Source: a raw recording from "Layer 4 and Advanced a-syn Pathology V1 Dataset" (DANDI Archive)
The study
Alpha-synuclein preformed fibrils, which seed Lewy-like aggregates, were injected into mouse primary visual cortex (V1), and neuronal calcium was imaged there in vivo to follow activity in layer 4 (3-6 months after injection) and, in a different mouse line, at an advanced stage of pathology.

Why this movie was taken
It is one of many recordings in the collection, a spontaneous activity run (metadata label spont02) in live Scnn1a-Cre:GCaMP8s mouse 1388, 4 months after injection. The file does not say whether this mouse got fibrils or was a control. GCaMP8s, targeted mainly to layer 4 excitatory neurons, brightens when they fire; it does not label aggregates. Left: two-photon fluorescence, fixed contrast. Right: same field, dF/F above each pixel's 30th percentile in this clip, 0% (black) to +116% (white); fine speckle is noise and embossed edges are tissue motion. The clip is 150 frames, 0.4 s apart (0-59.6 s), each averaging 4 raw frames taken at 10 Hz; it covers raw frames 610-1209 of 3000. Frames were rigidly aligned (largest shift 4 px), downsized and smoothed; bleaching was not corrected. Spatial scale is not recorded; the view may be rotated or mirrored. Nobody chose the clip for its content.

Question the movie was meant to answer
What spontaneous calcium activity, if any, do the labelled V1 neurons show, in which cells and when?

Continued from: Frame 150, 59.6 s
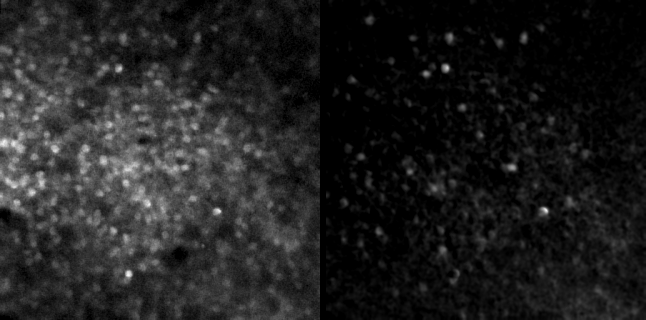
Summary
Layer 4 excitatory neurons of V1 receive thalamic input and excite each other, and GCaMP8s reports their spiking as calcium enters and is cleared. For the first 43 s of this minute of spontaneous activity, small, changing sets of scattered neurons brightened while most neighbours stayed near baseline. Single neurons rose and faded over one to several seconds, often more than once; one fired from about 3.2 to 11 s and again near 16, 23, 32 and 41 s. From 16 s it rose together with a neighbour three times. A local group rose nearly together by 14.4 s, the population fell almost silent at 17.2-17.6 s, and a looser group was recruited at 23.2-25.6 s. After a lull near 40-43 s a largely different set took over: about seventeen neurons by 45.2 s and more than thirty by 50.4 s, while nearly all the earlier cells went quiet. This plateau collapsed between about 55 and 58 s. Sparse, asynchronous activity remained at 59.6 s.

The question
The movie answers much of the question. Labelled neurons do show spontaneous calcium activity. It is sparse, never becomes a field-wide burst, and has two regimes: turnover within seconds up to about 43 s, then a stable co-active set for about ten seconds. Of roughly 75 neurons strongly active before 42 s, only about seven belong to the 33 of the plateau. A depth shift does not explain the exchange: a point-like speck, the vessels and an isolated soma keep the same contrast throughout, and silent tissue looks the same before, during and after. The clearest single responses are somata that brighten in both raw fluorescence and dF/F while neighbours do not, such as the cell beside the small central gap at 27.6 s and the dense-edge neuron at 50.4 s. The movie cannot give spike counts or establish who drives whom. Cells that fire for most of the minute are understated, because dF/F takes its baseline from the clip itself. It says nothing about synuclein effects, because treatment is not stated.

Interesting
First, one set of neurons replaced another at about 43-45 s and held for about ten seconds. Ensembles of co-active neurons are known from spontaneous activity in mouse V1 (PMC8376248), and arousal and movement modulate V1 (PMC6562203), so a change in behavioural state, gaze or visual input, or competition through shared inhibition, could be the cause. I am confident that firing changed, but not why. Pupil, running and eye-position records, and a search for the same set in the rest of the run, would help.

Second, some neurons stayed raised for several seconds, far longer than GCaMP8s should after a brief burst. Prolonged spiking is likely (moderate confidence), though slow calcium clearance could add to it. In other work, layer 2/3 neurons of somatosensory cortex were more active and more synchronous nine months after fibrils were injected into the striatum (PMC8643497), but nothing here shows that pathology is involved. Cell-attached recording during imaging, then comparison of fibril-injected and control mice, would test this.

Third, an isolated soma below the dense patch is bright in raw fluorescence throughout, standing out from its surroundings almost equally all minute, and has little dF/F. It may have high resting calcium or indicator filling its nucleus, or fire steadily enough to hide in its own baseline. I am unsure which. High-resolution imaging of its nucleus and cell-attached recording would help.

